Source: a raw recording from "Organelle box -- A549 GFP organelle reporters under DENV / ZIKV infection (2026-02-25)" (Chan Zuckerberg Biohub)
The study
Live human lung adenocarcinoma cells (A549), each well carrying one GFP-tagged organelle marker (EDC4, MAP1LC3B, NCLN, ATP1B3 or GOLGA2), were imaged in 3D every 6 h on a spinning-disk confocal in four conditions: two uninfected replicate wells, Dengue virus and Zika virus.

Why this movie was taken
It is one of 9 fields of the Zika well with the ATP1B3 marker, part of a systematic collection comparing organelles with and without infection; it was not chosen for what it shows and may be uneventful. Companion fields cover uninfected wells A4 and B4 and Dengue well C4. Left panel: GFP-ATP1B3, a plasma membrane marker, as a maximum projection that may not span the whole cell depth; shown with gamma 0.7 and fixed contrast, and the brightest parts can saturate. Right panel: label-free phase, one plane, reconstructed from brightfield. Scale 0.352 µm per pixel. Only 4 frames, at 0, 6, 12 and 18 h after the first; filming began a few hours after virus was added, exact delay and dose not given. No channel reports which cells are infected. Cells can move, divide or detach unseen between frames. No correction for bleaching, drift or focus was added. Fields of one well may overlap and are not independent replicates.

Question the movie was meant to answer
Do the distribution or brightness of the membrane marker, or the shape and number of cells, change over 18 h in a Zika-exposed well, and does any change differ from the uninfected and Dengue wells?

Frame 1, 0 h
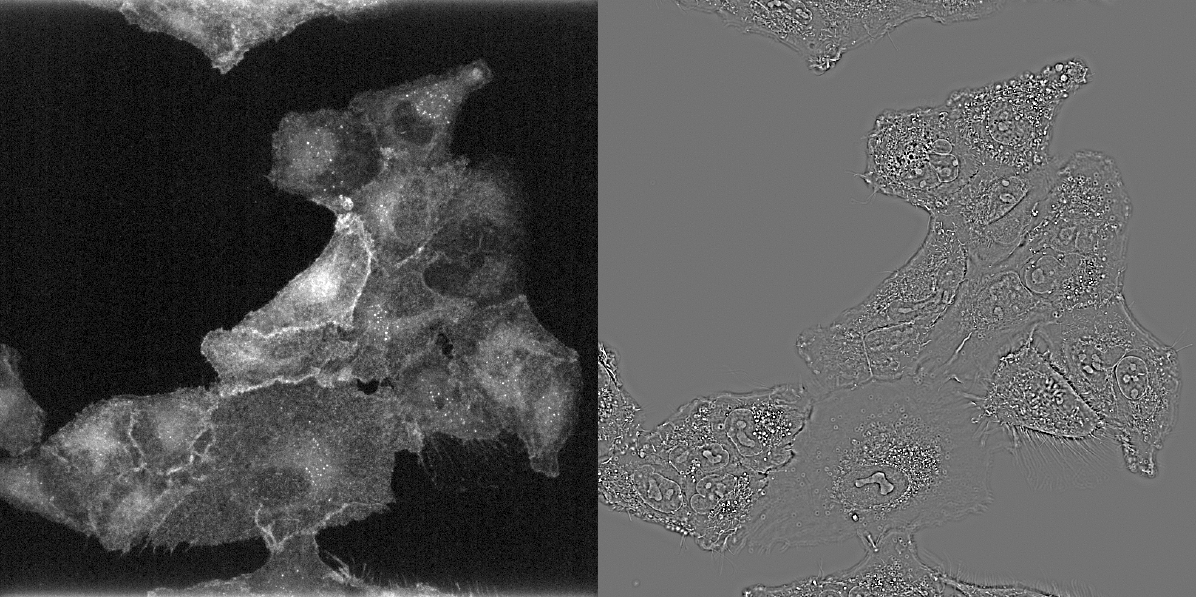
These A549 lung epithelial cells carry GFP on ATP1B3, the β3 subunit of the Na,K-ATPase. In general, a β subunit helps the catalytic α subunit fold, only assembled pairs leave the ER, and unassembled subunits are held back and degraded (PMC8192048). The pump then exports sodium and imports potassium at the plasma membrane. Zika virus enters by endocytosis and replicates on remodelled ER membranes, so infection could alter the marker's synthesis, delivery or uptake, or the cell's shape and adhesion.

A few hours into exposure, most cells are attached and well spread, in subconfluent islands with free edges. ATP1B3 covers their surfaces and forms bright lines along some cell-cell contacts, where two membranes meet and stand nearly edge-on, so brightness there need not mean more pump per area. Scattered puncta, often clustered beside nuclei, are probably endosomes or lysosomes carrying the protein. Neighbours differ clearly in brightness, most likely through unequal expression or cell thickness.

Phase shows nuclei with distinct nucleoli and granule-rich cytoplasm. One cell beside the unusually large flat cell is the exception: it has pulled in its margin, leaving a fan of retraction fibres, and holds a clump of short rods with no visible nuclear outline, so it is probably entering mitosis. Another cell, at the island's upper edge, holds conspicuous vesicles. No cell looks blebbed or dying. Nothing identifies infected cells, so this is an early-exposure reference, not an uninfected baseline.

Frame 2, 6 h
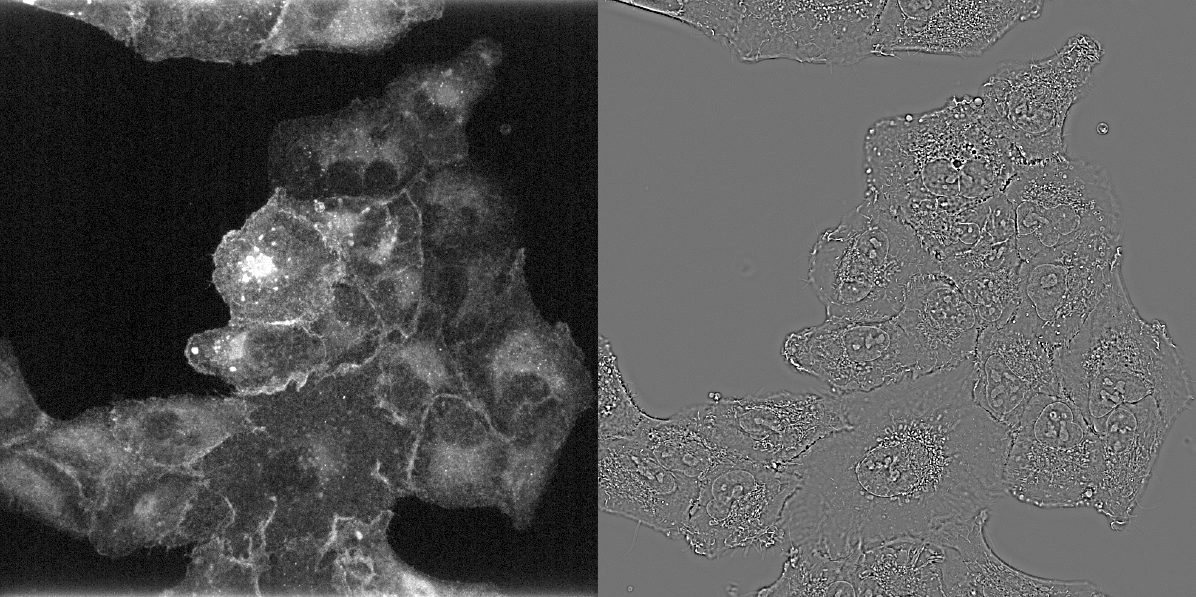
In several cells ATP1B3 has gathered on internal membranes beside the nucleus while the island stays intact. The bright elongated cell at the free edge, if it is the same one, has become broader and rounder in outline. It now holds a dense cluster beside the nucleus ringed by large puncta, where at 0 h it had a smoother central glow. The neighbour below, a cell deeper in the island and the cell at the upper tip show similar patches; the tip cell held only puncta there before. The patches cover roughly 50 to 100 µm², and could be Golgi, recycling endosomes, lysosomes or condensed ER holding new pump subunits. Zika could do this, since flaviviruses gather ER into juxtanuclear replication compartments of 50 to 300 µm² (PMC10754076), but so could high expression or a different projection depth, and infection is unmarked. Surface and contact signal persists, so the pump subunit has not simply left the membrane.

Elsewhere cells have rearranged: small gaps beside the large flat cell have closed, and more contacts now appear as lines. Where the fibre-fringed, probably mitotic cell stood, two spread cells with clear nuclei now lie, so it most likely divided. The flat cell's surface has dimmed by about 30% while the edge cell's has not, which points to thinning or less pump there more than to bleaching. Phase shows spread cells with intact nuclei and no clear cytopathic collapse.

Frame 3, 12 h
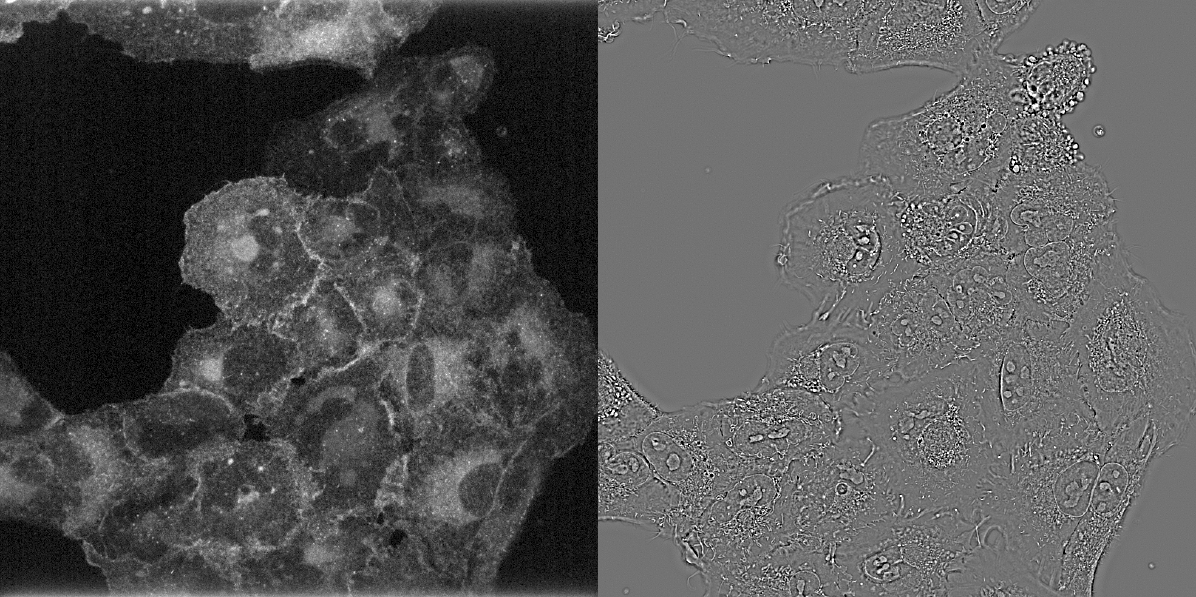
The clearest change is in cell shape: the cell at the island's upper tip, spread at 6 h, has become compact and covered in round blebs, and a cell just below it also looks shrunken and blebbed in phase. This is probably early apoptosis, with actomyosin contraction pushing membrane off the cortex. Zika infection, unrelated stress or rounding for division cannot be told apart here. Most neighbours remain spread and keep moving, closing the open notch beside the large flat cell and leaving only tiny gaps.

ATP1B3 did not keep building up inside the bright edge cell. As that cell spread a broad lamella, its cluster gave way to a dimmer, smooth round patch with a few bright bodies beside it, so the 6 h shift looks partly transient, or depth-dependent. The cell's nucleus is pushed aside and curved around this patch. Compact patches of about 55 µm² also lie beside nuclei in several other cells; they may be Golgi, recycling endosomes or condensed ER. Flaviviruses pack perinuclear ER into dense, crescent-like zones (PMC7708840), and newly made ATP1B3 passes through the ER, so the marker could fill such a zone without proving it is there. Contact lines persist, but ATP1B3 signal per cell area has fallen to about four fifths of its 0 h level as cells have spread over more ground.

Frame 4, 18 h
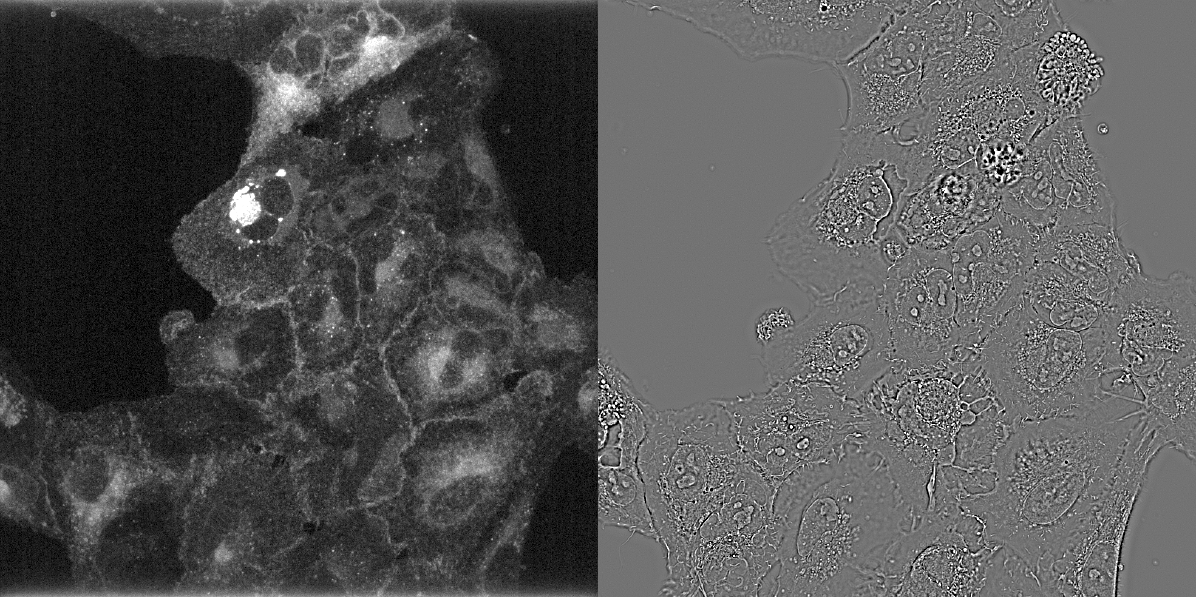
ATP1B3 is again concentrated inside the free-edge cell, now much more strongly, with a saturated juxtanuclear cluster of about 110 µm². The cluster sits in the hollow of a lobed or double nucleus: the two dark compartments beside it contain nucleoli in phase, and large puncta decorate their outlines. Its broad surface has only about half the signal it had at 6 h. The pool either refilled or was missed by the 12 h projection. Golgi retention, condensed ER or endolysosomal accumulation could each explain it, but the cell's infection state is unknown. Less intense compact patches lie beside nuclei in many neighbours.

Blebbing has advanced: the tip cell is a compact, blebbed ball, rounded granular bodies lie within the island, a small blebbed cell or fragment sits at the free edge, and a cell in mid-island has pulled in, leaving a mesh of strands at its border. Persistent blebbing favours cell death over mitosis, whatever its cause. In the upper sheet, which now bridges to the island, ATP1B3 outlines several round voids. The largest coincide with nuclear lobes holding nucleoli, so they are probably nuclei ringed by pump-bearing membrane, not the ER-derived vacuoles Zika induces in other cells (PMC6971992).

Most neighbours remain spread, with contact lines intact, but the marker's average signal per cell area is now about a third below 0 h. The movie alone cannot attribute these changes to Zika.

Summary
ATP1B3 helps the Na,K-ATPase catalytic subunit leave the ER and reach the plasma membrane, so its distribution reflects synthesis, delivery and uptake. At 0 h, A549 cells formed spread islands, with ATP1B3 on surfaces and contacts and in small puncta, and one cell was probably entering mitosis. By 6 h that cell had been replaced by two, and compact juxtanuclear patches had appeared in several cells, the brightest in one free-edge cell. At 12 h this cell, if the same one, showed a smooth, dimmer patch with its nucleus curved around it, and at 18 h a saturated cluster in the hollow of a lobed or double nucleus. Contact lines persisted, but average surface signal fell. The cells meanwhile migrated, closing gaps and joining the upper sheet by 18 h. Two cells at the upper tip blebbed at 12 h. By 18 h the tip cell was a compact blebbed ball, and rounded bodies lay within the island and at its edge, suggesting scattered death within a largely spread, connected layer.

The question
Marker distribution, brightness and the shape of a few cells all changed. ATP1B3 signal per cell area fell steadily, by about 32% over 18 h. It fell by 48% in a second Zika field and by 30% and 44% in two Dengue fields, but changed only by about -6% and +8% in one field from each uninfected well. If the wells were exposed equally, bleaching alone does not explain this; thinner cells, reduced synthesis or delivery, and well-to-well differences could. Compact juxtanuclear patches also became more prominent in the Zika and Dengue fields, from 6 h in Zika, while uninfected cells mostly kept a diffuse perinuclear glow. Automated spot counts agree only at a strict contrast threshold, so this is a tendency. It does not separate Zika from Dengue. Cell coverage rose from about 45% to 65% of the field, with no net loss evident. Blebbing is not specific: an uninfected field also held a blebbed ball at 6 h. In other work, A549 monolayers given Zika began to round up at about 24 h after infection (PMC9431523), so scattered death here is plausible but unproven as viral. With one or two fields per well and infection unmarked, these are associations.

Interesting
1. The juxtanuclear patches could be ER gathered into replication compartments, which Zika and Dengue both form beside the nucleus (PMC10754076). Their size, about 50 to 130 µm², and the curved nuclei fit, but in that study the compartments rose from 16 h after infection, later than the first patches here probably appeared. Golgi or endolysosomal accumulation and overexpression remain possible. Staining for double-stranded RNA, an ER marker, Golgi and LAMP1, in full z-stacks, would distinguish them.

2. The surface dimming may mean that less pump reaches the membrane. Stress can hold the β subunit in the ER of alveolar epithelial cells and lower surface pump, as high CO2 does (PMC7073107). Whether Zika does so here is a guess. Surface biotinylation with viral envelope staining, cell by cell, would test it.

3. The blebbed tip cell has weak ATP1B3 signal at 18 h. Dying cells might lose the pump, or might be dim expressers or lie partly above the projection; this one was already dim at 6 h. Death is likely; pump loss is speculative. Annexin V, a caspase reporter and full-depth imaging would test this.

